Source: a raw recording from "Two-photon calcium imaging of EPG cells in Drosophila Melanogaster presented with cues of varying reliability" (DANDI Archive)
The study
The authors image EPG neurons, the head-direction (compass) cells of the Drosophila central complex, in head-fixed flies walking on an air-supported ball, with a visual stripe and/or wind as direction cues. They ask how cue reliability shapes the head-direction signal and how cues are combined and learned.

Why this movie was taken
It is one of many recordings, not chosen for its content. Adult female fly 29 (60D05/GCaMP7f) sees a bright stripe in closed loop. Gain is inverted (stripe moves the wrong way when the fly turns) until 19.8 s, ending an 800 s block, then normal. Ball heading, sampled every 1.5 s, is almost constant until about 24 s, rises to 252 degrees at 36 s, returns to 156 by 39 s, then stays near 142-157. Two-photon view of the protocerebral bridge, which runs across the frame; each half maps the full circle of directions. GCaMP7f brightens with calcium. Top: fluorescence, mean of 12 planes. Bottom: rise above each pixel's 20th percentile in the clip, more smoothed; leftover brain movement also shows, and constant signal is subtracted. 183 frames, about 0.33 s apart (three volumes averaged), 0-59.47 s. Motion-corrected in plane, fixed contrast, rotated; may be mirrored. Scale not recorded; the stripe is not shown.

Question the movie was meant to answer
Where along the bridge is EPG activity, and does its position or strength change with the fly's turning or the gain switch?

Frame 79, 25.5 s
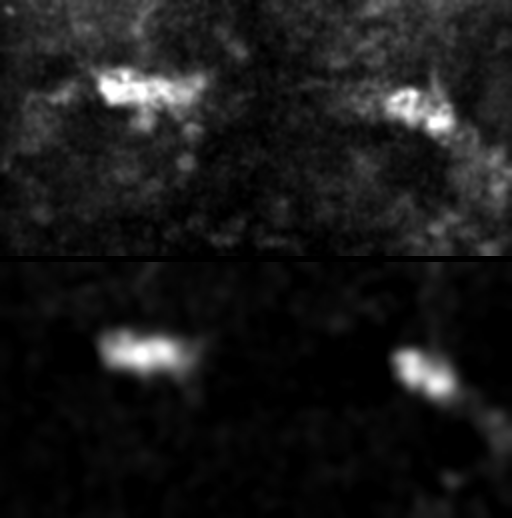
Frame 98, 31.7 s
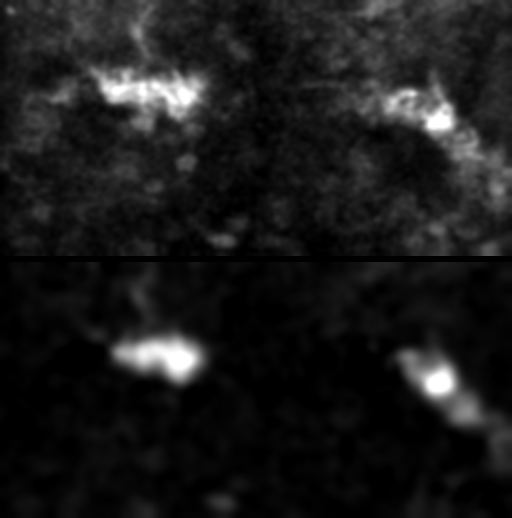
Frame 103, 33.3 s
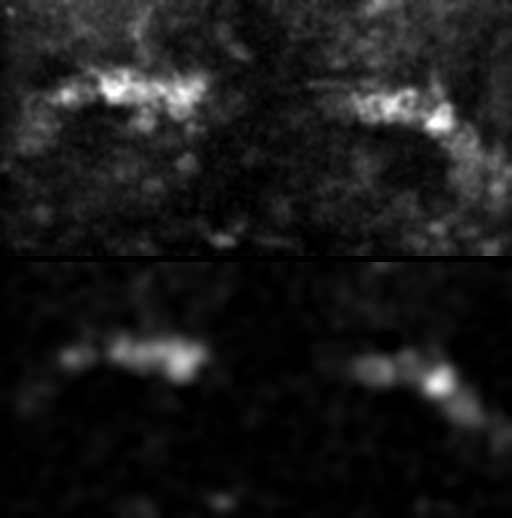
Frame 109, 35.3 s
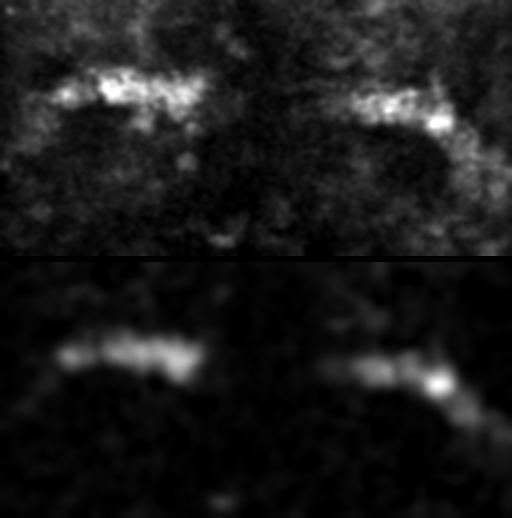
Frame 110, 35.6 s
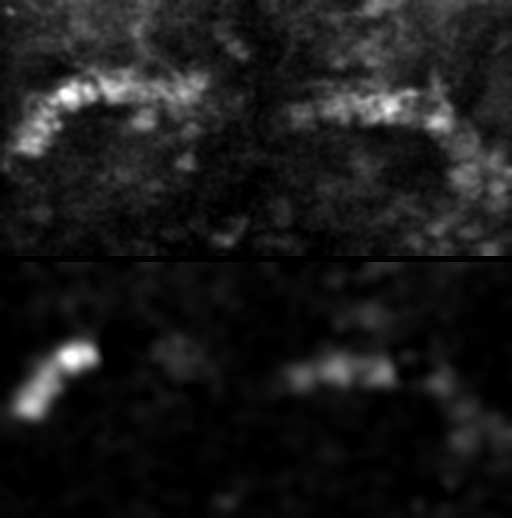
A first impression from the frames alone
The compass bump is held near its old heading through most of a large turn, then catches up in one sample. Frames: after a one-glomerulus step at 25.2-25.5 s, the EPG bump slips back by 30.7 s and stays within about one glomerulus of its start until 35.3 s. At 35.6 s activity leaves the midline-side block of the first half (the half whose bump starts near the midline) for its outermost glomeruli, and extends toward the midline in the other half. Background: the ball turned well over 100 degrees before the swing, and gain was already normal. Established: PEN drive normally moves the bump smoothly with turning. Inference: a strong input, perhaps a stripe mapping altered by 800 s of inverted gain, held the bump until turn-matched EPGs won. This resembles a first-order switch more than integration with low gain.

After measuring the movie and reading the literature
Fly compass lags a turn, then jumps
In one fly, the brain's compass signal stayed close to its old direction for about ten seconds while the ball turned by more than half a circle, then moved to roughly the opposite side within about a third to two thirds of a second and again came near the measured turn.

Two tests that the interpretation needs could not be run: full-rate ball heading and stripe angle for this fly are not in the clip, and there is no behaviour video. One test came out partly against my leading account: in the other five flies slow turns under normal gain were usually followed by the bump (14 overlapping windows, median ratio near 0.9, wide scatter).

What is seen is one event in one fly. The compass bump was steady while the fly stood still. When the ball began to turn at about 24 s it stepped by less than one glomerulus in the expected direction, held, slipped back at 30.7 s and stayed near its start until 35.3 s, by which time the ball had turned about 200 degrees. Then activity moved by about 100-180 degrees, depending on analysis, in both halves of the bridge in the same frame. It followed the later reversal of the turn and ended short of heading.

Could processing have made it? Each frame averages three volumes and twelve planes, so a sweep faster than about 0.3-0.6 s would look like a jump; brief brightening of intermediate glomeruli hints at one. Subtracting a baseline from within the clip changes where the bump lands, not the hold or the timing. About 80 px at the midline are nearly dark in this fly, which hides part of the bridge. A 60 s excerpt cannot tell how common such events are. Background structure was stable apart from small correlation dips.

Repeats are few. A hold through at least 90 degrees followed by a fast move occurs in 2 of 5 other flies, both soon after entering inverted gain, and after leaving inverted gain in 1 of 3 flies. The jump I earlier cited from fly 28 in normal gain followed little turning and does not count. So a link to cue conflict is not excluded; a link to leaving inverted gain rests on one fly.

A reversed stripe map would explain the backward slip and a switch near 180 degrees, but this fly's mapping is unknown and the bump ended nearer the ordinary prediction. A sticky attractor under a slow turn is slightly favoured, from one model paper that cites fly data, against two papers that did not see sticking in flies. Ball readings that were not real turns also remain possible. The cause is therefore open.

The source paper describes unpredictable bump movement early in inversion and block-level remapping, not this event in the text read. The nearest paper opened is PMC9286743; what is left as new is a spontaneous hold and jump with a stripe in view.

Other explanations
(1) Stripe map altered or reversed by 800 s of inverted gain, about 25%. For: some flies remap in the source; backward slip; reversed stripe and self-motion predictions oppose for small turns and coincide near 180 deg, about where the bump went. The two other hold-and-move events fall in early inverted gain, when cues also conflict. Against: only 1 of 3 post-inversion flies; this fly was still in the inverted part of the clip, so remapping is unknown; final bump (84-158 deg by method) is nearer the ordinary prediction (+150) than the reversed one (+210). (2) Ball readings that were not true turns (grooming, slip, tracking error), about 20%. For: fly still before 24 s and nearly still after 39 s. Against: first step and the 252 to 156 deg reversal are matched by the bump. Needs behaviour video, not available. (3) Fast real turn between samples near 35.6 s explains much of the jump, about 10%. Against: heading was already 122 deg at 30 s and 184 at 34.5 s; the 34.5-36 s change was 68 deg. Needs full-rate ball data. (4) Imaging, depth or processing artefact, about 3%. (5) Something else, about 7%.

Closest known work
Nearest: PMC9286743 (opened). Same: failed integration of slow turns, and jump instead of slide for shifts beyond about 90 deg. Differs: slow-turn failure is in darkness and jumps are forced by an imposed stimulus. Left as new: one spontaneous hold-and-jump with a visible stripe, about 16 s after inverted gain ended. PMC5440168 (opened): model bump gets 'stuck' on slow turns, not seen in its imaging. PMC11537979 (opened): predicts such failures for discrete small networks, but reports none apparent in flies in darkness. PMC11365315 (opened): model of integration giving way to winner-take-all in cue conflict; no such recording. PMC12321575 (opened): same dataset, block-level remapping. Seelig and Jayaraman 2015 (PMC4704792) could not be opened; Kim et al. 2017 known here only as cited in PMC9286743.

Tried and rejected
Phase on dF and on dF/F unwraps the jump in opposite directions (149 deg up, about 177 deg down), so direction is not claimed from phase. The first 'longest hold' statistic (252 deg) spanned the jump and was replaced (then 37). My earlier count of holds in 4 of 5 other movies used that loose test; with phase range at most 50 deg, at least 3 s and at least 90 deg of turning it is 3 of 5 (flies 16, 28, 24), all in inverted gain, none in normal gain. My earlier use of fly 28 at 11 s as a normal-gain counterexample is withdrawn, and so is its '145 deg lag'. Turn-size gain per 1.5 s was too scattered (slopes -0.76 to 1.76). Fits with R2 below 0.5 at either end were not counted. Mixture fitting cannot separate a jump from a sweep shorter than a frame.

